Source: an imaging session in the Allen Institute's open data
# Same picture, different neurons: visual cortex in an impatient mouse

Two minutes into its task, a mouse was shown a photograph, and 25 neurons in its primary visual cortex responded strongly. For the next 46 minutes they mostly ignored that photograph while other cells answered it. Then, in the middle of a series of identical flashes, most of them came back and their rivals dropped out.

Clear switches happened about once a minute in this session, usually as the animal moved. Movement also predicted whether the cortex rebounded after each flash, and how widely it reacted when a flash went missing. The cells could tell which picture was on the screen almost without error. Which of them carried that message, and what they did between pictures, varied with what the mouse had just done.

## The circuit and the experiment

Primary visual cortex receives the retinal image through the thalamus, mainly in layer 4, which passes it up to layers 2 and 3. Most neurons there are excitatory and respond to features in a small part of the visual field. Inhibitory neurons regulate them, including somatostatin cells and the VIP cells that inhibit somatostatin cells. At the top lies layer 1, whose few neurons are inhibitory and sit among long-range inputs.

This recording followed 1,621 neurons in a five-month-old male mouse. They lay in eight planes of one block of cortex 400 µm wide, from layer 1 (46 µm deep) to about the top of layer 4 (317 µm). Excitatory and inhibitory cells alike made a fast calcium sensor, jGCaMP8s, concentrated in the cell body. Activity is given as percentage change in fluorescence (ΔF/F), and differences in percentage points.

For an hour, one of eight photographs flashed for a quarter of a second every 0.75 s. The head-fixed mouse earned water by licking when the picture changed. Early licks postponed the change, and 151 flashes were omitted without warning. Grey screen came before and after the task, and a film closed the session. By protocol this session introduces a new set of pictures to a trained mouse, although this animal's history could not be checked.

The mouse averaged 27 cm/s on its wheel beforehand, then nearly stopped when the pictures began. It walked slowly for 18% of the task. It did not lick for the first four minutes, letting 21 changes pass, and afterwards caught 96 of 97. It also made 788 unrewarded bouts of licking. These stretched the series of identical pictures to a median of 29 flashes and a maximum of 135.

## Selective cells that keep adapting

Two thirds of the cells (67%) responded by at least 5 points to some picture, typically to two of the eight. Only 7% were suppressed that strongly. The population's response to a changed picture was three times its response to the preceding repeat, 7.6 points against 2.4, and twice its response to repeats that drew a lick.

The long series showed that adaptation has a fast and a slow part. In cells that preferred the current picture, the response fell from 40 points on the first flash to 22 on the second, 18 around the tenth and 12 beyond the forty-fifth. Allowing for movement and for activity linked to arousal removed only about a quarter of the slow decline. Fast synaptic depression followed by a slower loss of excitability could explain the two parts. Either process would let a fresh picture stand out by recruiting rested cells.

## The cells that represent a picture switch abruptly

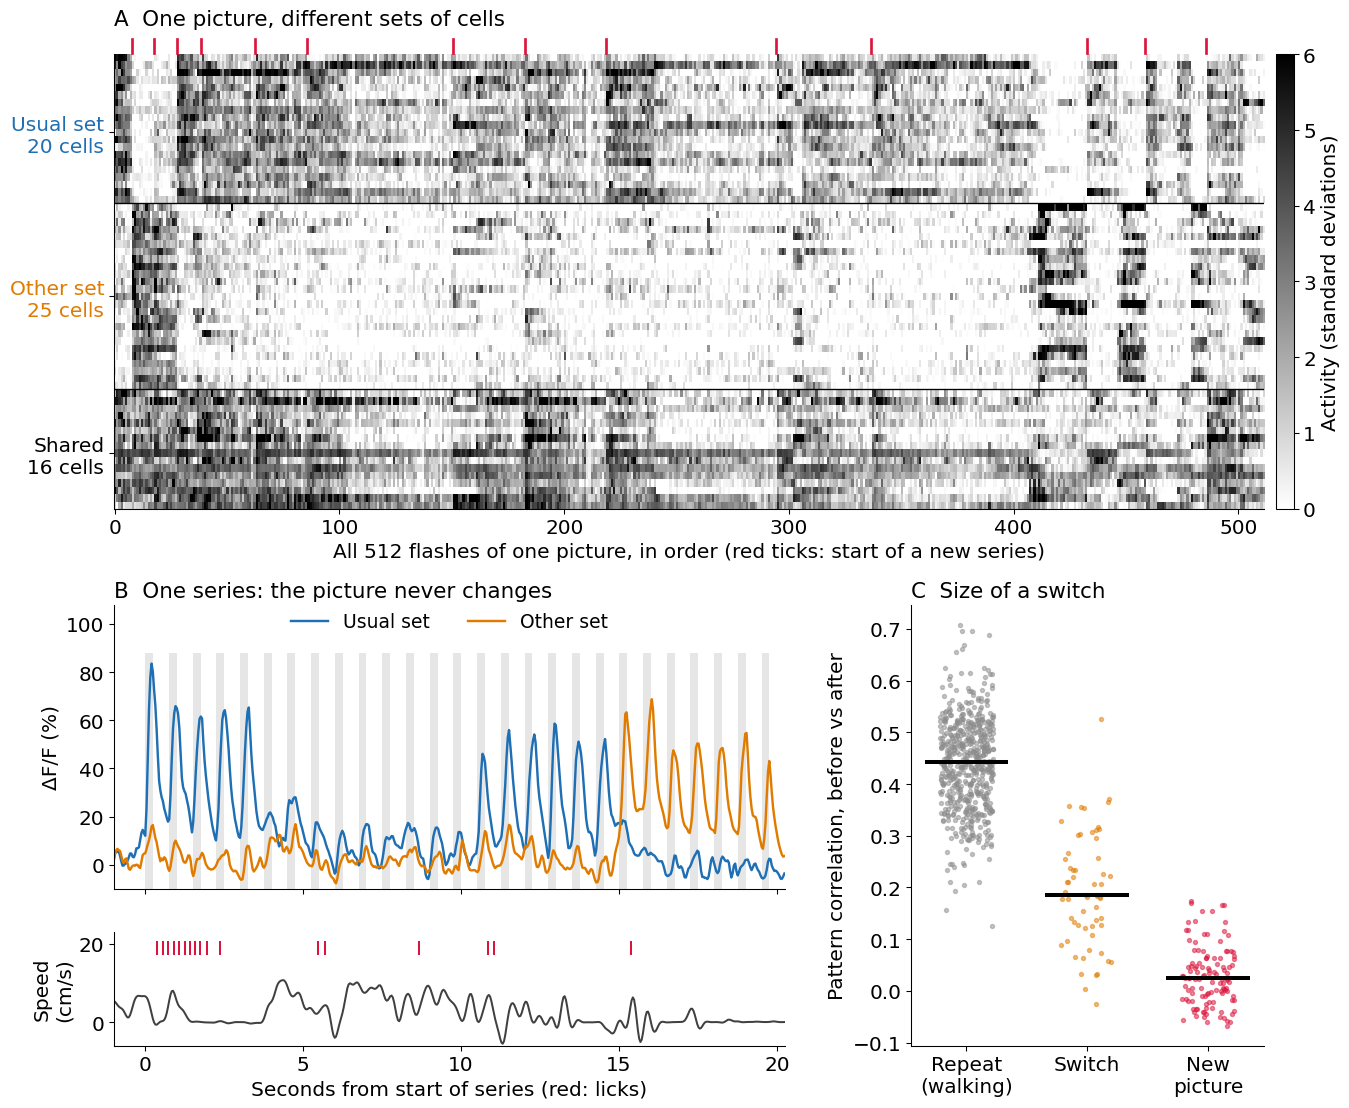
Panel A follows the cells that answered one picture, chosen as a clear example. Twenty formed its usual set, 25 formed an alternative set, and 16 took part in both. They were identified in the first 20 minutes of the task. In the last 12 minutes the two sets still traded places (correlation −0.71). The usual set fell from 35% to 6% ΔF/F when the other rose from 6% to 45%. The sets were intermingled and spanned the same depths. During the lull in panel B, 51 further cells took over.

Across all eight pictures there were 60 clear switches within series, meaning sharp breaks between two stable patterns, and many smaller shifts. At a typical switch, 52% of the strongly active cells dropped out, compared with 17% at an ordinary repeat during walking and 84% at a real change. Activity patterns before and after a switch correlated at 0.18, against 0.44 for repeats during walking and 0.02 for real changes (panel C). The weaker responses of the still mouse correlated at only 0.29 across ordinary repeats.

The whole depth of the block switched together. Of 56 switches found using only the upper four planes, 55 also showed in the lower four. When each cell's timing was shifted independently within a series, only one to five switches remained.

Wheel movement immediately preceded 87% of switches, against 42% of flashes in general. Switches came at 3.6 per minute during walking and 0.65 per minute otherwise, although strong responses during walking also make them easier to see. Yet the alternative set was not simply a set of walking cells, because the mouse was stationary for 60% of its late appearances. Slipping focus is also unlikely: the cells' brightness between flashes changed no more at switches than at real changes.

The likeliest explanation is that the eyes moved. Head-fixed mice make horizontal gaze shifts of about 12°, tied to attempts to turn the head (Meyer and colleagues, 2020). Such a shift would put a different part of the photograph in front of each neuron and hold it there. Gaze should also carry over from one picture to the next, and something did, as any lasting state might. When a series ended in an unusual pattern, the next picture tended to begin in an unusual pattern too (correlation about 0.35 over 118 changes, after allowing for movement and arousal). Eye position was not available, so this remains an inference.

## A switch only partly imitates a change

Switches pose a problem for an animal whose job is to notice change. They brought in enough fresh activity to raise the population response to 6.1 points, from 4.4 on the flash before. That approaches the 7.6 of a real change, although it is a smaller step.

Picture identity survived. A linear readout of the population named the picture on 99% of flashes from series it had never seen, and did nearly as well just after switches. Deprived of all examples of the alternative set in panel A, it still recognised that set's early appearances, which overlapped more with the usual pattern, but only 16 of its 55 late ones. The codes for one picture can therefore differ enough that a downstream area may have to learn that they belong together.

The mouse licked at 14 of the 54 switches that came after it began working. About six licks would be expected from its usual timing, and nine given its wheel movements as well. Most switches came just after a lick, when the mouse rarely licked again. Where it had waited at least 1.5 s, it licked at 9 of 17, against about five expected. It may sometimes have been fooled, or one movement may have produced both lick and switch. Visual cortex is known to receive a signal about eye movements from the pulvinar nucleus of the thalamus (Miura and Scanziani, 2022), which could help to discount self-made changes.

## In stillness, a flash is followed by a dip and a rebound

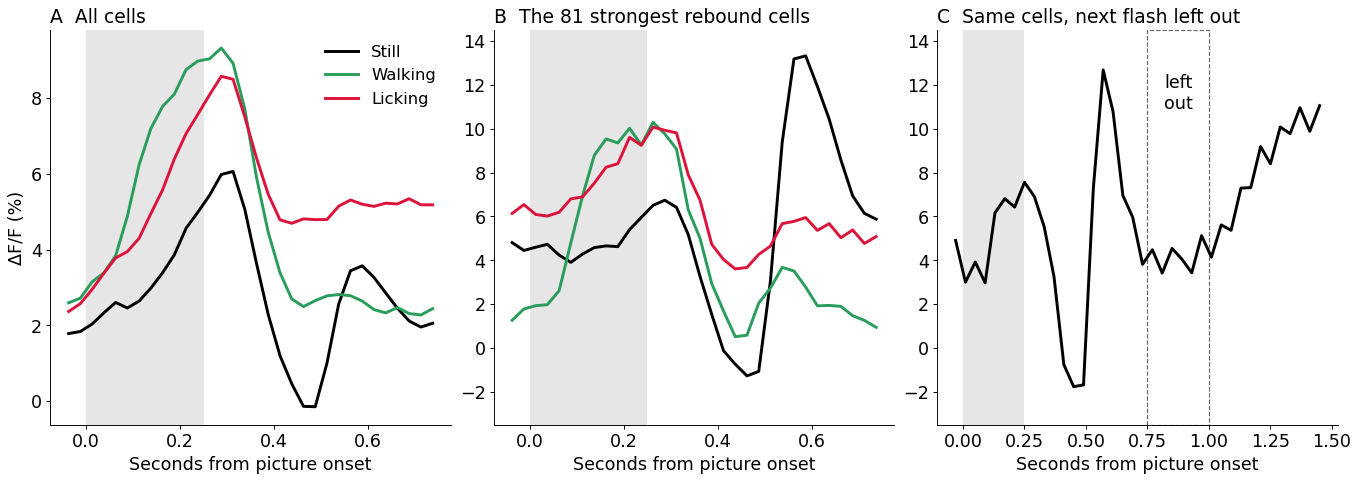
When the mouse sat still, a repeated picture produced two waves of activity. The population peaked 0.31 s after picture onset, fell to a trough at 0.47 s, and rose again at 0.58 s. By then the screen had been grey for a third of a second. The rebound averaged 2.9 points, about half the height of the first peak above the trough. It followed 84% of 2,122 flashes and was detectable in 62% of cells, or 30% with all the glow of the surrounding tissue subtracted.

Some cells specialised in it. In the still mouse, the strongest 5% responded weakly to the picture itself, then jumped by 12 points in about a tenth of a second (panel B, which shows flashes not used to choose them). Their cell bodies brightened 3.6 times as much as the surrounding tissue, so the signal was their own. The rebound grew with depth, from 1.0–1.5 points in the top two planes to 4.3–4.7 in the bottom two, although deeper cells also collect more light from their neighbours.

Walking abolished the population rebound (−0.1 points) while more than doubling the response to the picture. A lick nearly abolished it too (0.5). It was also missing after the first flash of a changed picture, in the 14 early cases when the mouse neither moved nor licked. It was unlikely to be anticipation of reward, since repeats evoked it at full size before the mouse had licked at all.

The two peaks lie 0.27 s apart, almost exactly the length of a flash, so the rebound could be a late response to the picture's disappearance. With only one flash length, this cannot be told from one beat of a rhythm. Visual stimuli can trigger a 3–5 Hz rhythm in mouse visual cortex (Einstein and colleagues, 2017), and that rhythm has been tied to the thalamus (Nestvogel and McCormick, 2022). A plausible mechanism is that inhibition silences thalamic cells after the flash and they burst on release, unless arousal keeps them depolarised.

When the next flash was omitted, however, the rebound cells showed no further beat on average (panel C), so this was a single bounce. And although similar oscillations emerge as stimuli become familiar (Gao and colleagues, 2021), this rebound was present in the first minutes and did not grow over the hour.

## A guess from rest comes with a surge and a sag

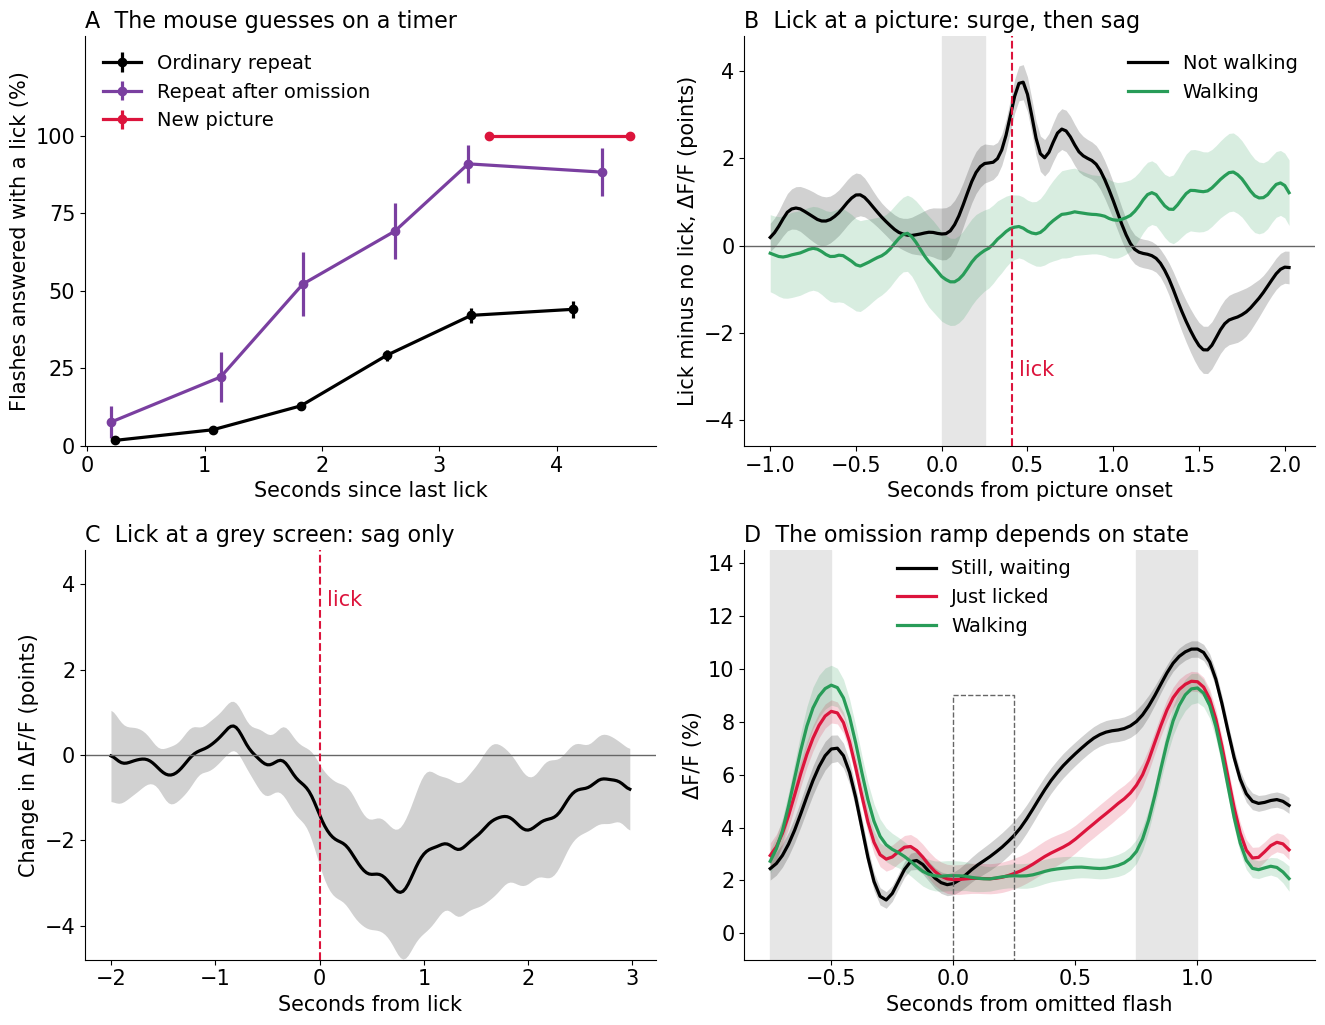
The mouse guessed on a rough timer, starting a bout of licking about every 3.75 s. It licked at 2% of repeats that came just after a lick, and at 43% once it had waited three seconds (panel A). Most guesses were one or two licks, made about 0.4 s after a flash.

The cortex followed this cycle when the mouse was not walking. Panel B compares repeats that drew a lick with repeats that did not, allowing for the picture and the time already waited. Activity began to climb about 0.1 s after picture onset, some 0.3 s before the tongue arrived. It peaked 3.7 points higher, partly because the usual dip failed to happen. About a second after the lick it sagged 2.4 points lower. Each swing involved about half the cells and at least matched the average response to a repeat.

Neither swing appeared for 74 guesses made during walking. From rest, 92% of guesses also jolted the wheel, so the swings may reflect whole-body movement.

The sag needed neither pictures nor water. Twenty-one bouts of licking at the grey screen after the task were followed by a similar drop of 2.7 points, but brought no surge (panel C).

The cells gave almost no advance warning of a guess. Timing and stimulus history told licked from unlicked flashes with a score of 0.73, where 0.5 is chance and 1 is perfect. Adding the activity of all the cells just before the flash raised this only to 0.74. The surge may be a pulse of arousal that briefly makes the cortex answer a picture as it does during walking, with a larger peak and a shallower dip. A chance strong visual response that provokes the lick would fit the early part as well. The sag could be inhibition recruited by movement.

## A missing flash excites a waiting cortex

When a flash was omitted, activity climbed through the gap in 44% of cells and fell in 8%. About a quarter climbed more than 5 points. Omission ramps are best known in VIP cells viewing familiar pictures (Garrett and colleagues, 2020). Here they were far too widespread to belong to VIP cells alone, and the pictures were nominally new.

The population's ramp depended on state (panel D above). It rose 5.3 points when the mouse was still and had not licked for at least 1.5 s. It rose about 1.5 points just after a lick, when it probably competed with the sag, and only 0.4 during walking. In the waiting mouse, activity reached 7.2%, nearly twice its level during minutes of grey screen. It was therefore more than a return to rest.

Omissions also affected behaviour. The mouse licked during only 6% of them, but licked at 52% of the unchanged pictures that came next, against 18% of ordinary repeats. The size of the ramp barely predicted those errors (score 0.56), whereas time since the last lick predicted them well (0.83).

The ramp need not be a signal of violated expectation. Each flash may leave behind inhibition, from which cells escape and overshoot when the next flash fails to renew it. This session cannot separate release from expectation.

## Layer 1 holds two groups with different concerns

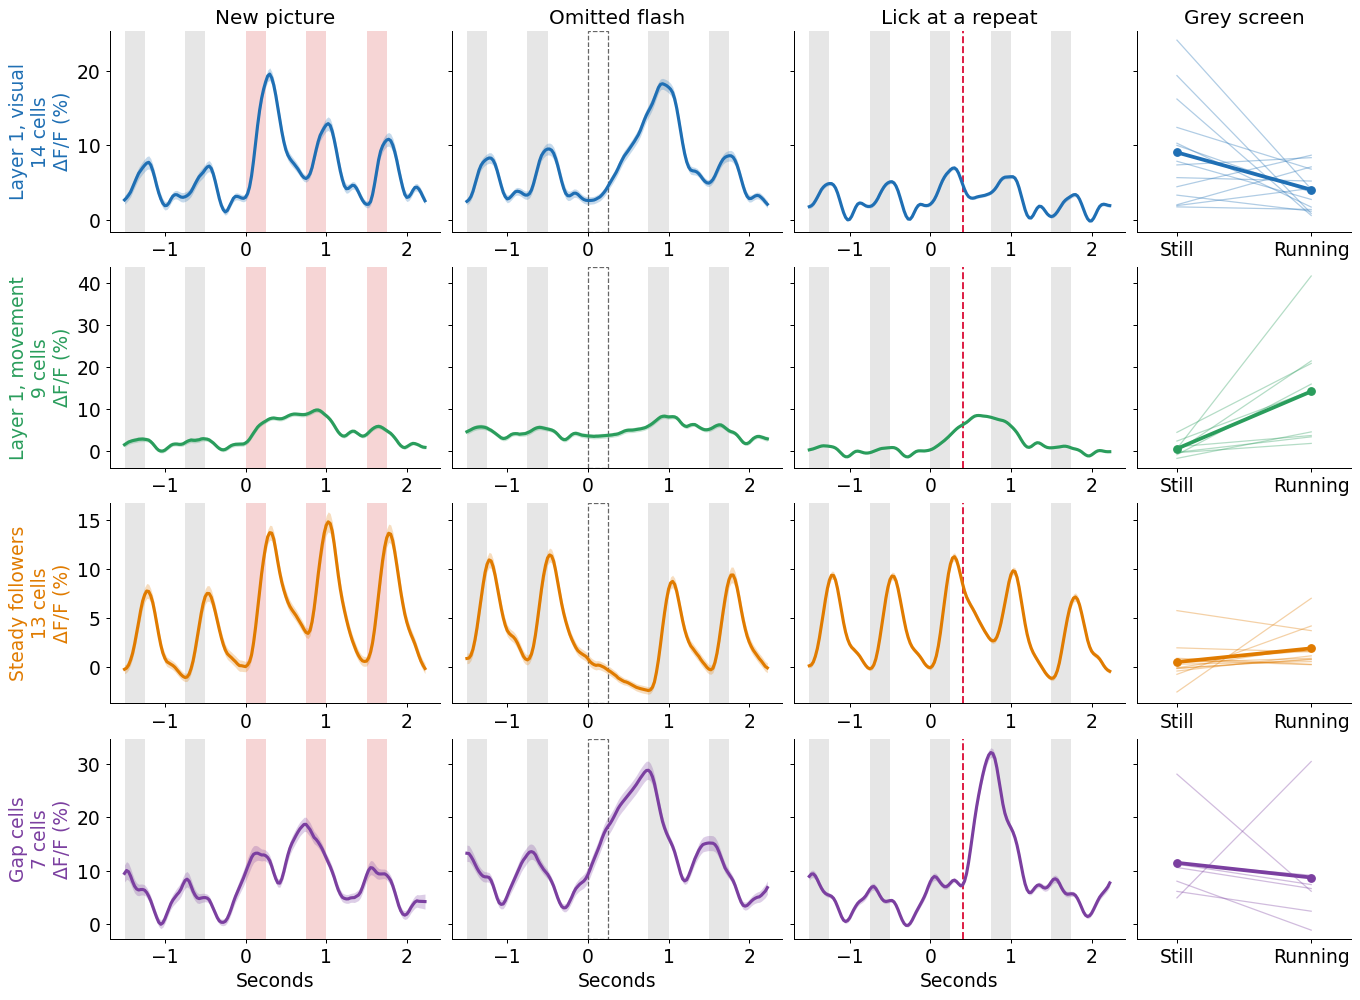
Beyond their responses to pictures, nearly all cells rose and fell together a little, with an average pairwise correlation of 0.06. Smaller groups were bound more tightly. Two stood out among the 52 cells of layer 1, which are presumably inhibitory.

Fourteen followed visual events (top row). They responded by 12 points to a changed picture and 2.8 to a repeat, and climbed 6.9 points during omissions. Fast running in front of grey lowered their mean activity from 9% to 4%, although several cells went the other way. Slow walking during the task more than tripled their response to flashes, a little more than in the population.

Nine others followed movement (second row). They barely registered repeated pictures, but rose by about 9 points with a lick. All nine were more active during running, going from 0.6% to 14% on average. They belonged to a group of 77 cells, scattered through all eight planes, that behaved similarly. The population as a whole did not brighten with running on grey (3.6%, against 4.0% at rest).

The division held during the grey periods, which played no part in defining it. With the population-wide fluctuation set aside, cells correlated at 0.16 within the visual group, 0.27 within the movement group and −0.07 between them. Layer 1 may thus supply inhibition timed either to visual events or to the animal's actions.

Other work finds that layer 1 cells rich in the α7 nicotinic receptor are more active during running, while neurogliaform cells vary (Bugeon and colleagues, 2022). The two groups may reflect such types and their different sensitivity to acetylcholine. That is a guess, since no molecular identities were available.

## A few cells follow every flash, and others fill the gaps

Thirteen cells, spread from 85 to 317 µm deep, followed the flashes unusually steadily (third row). As a group they responded to all eight pictures. A change raised their response only 1.6-fold, and the new picture's second flash took them as high as its first. During omissions they fell by 3.8 points while the population climbed. The film drove them to 18%, against about 1% on grey. Broad, sustained responses to large stimuli suggest somatostatin cells, which pool the activity of many excitatory neighbours.

Seven cells between 128 and 207 µm did the reverse (bottom row). Repeated pictures suppressed them by 2.6 points. They rose by 18 points during an omission and by 24 after an unrewarded lick, in both cases until the next picture cut them off. Six of the seven were less active during running, which is unlike most VIP cells.

Ten other cells, mostly from the wider movement group, are better VIP candidates. Pictures suppressed them by 6 points, omissions raised them by 21, and running on grey took them from 5% to 32%. They kept their omission ramp during walking, when the population lost its own.

The thirteen and the seven each kept fluctuating as a group on the grey screen, with correlations of 0.16 and 0.18, but the two groups were then independent of each other (0.01). Their opposition may therefore be imposed by the pictures. If the steady cells are inhibitory, their silence during an omission could release the gap cells. It cannot alone explain the wider ramp, because they fell at least as far during walking. Silencing them between flashes would test their role, just as tracking the eye would test the explanation of the switches. All this comes from one patch of cortex, in one mouse, on one day.

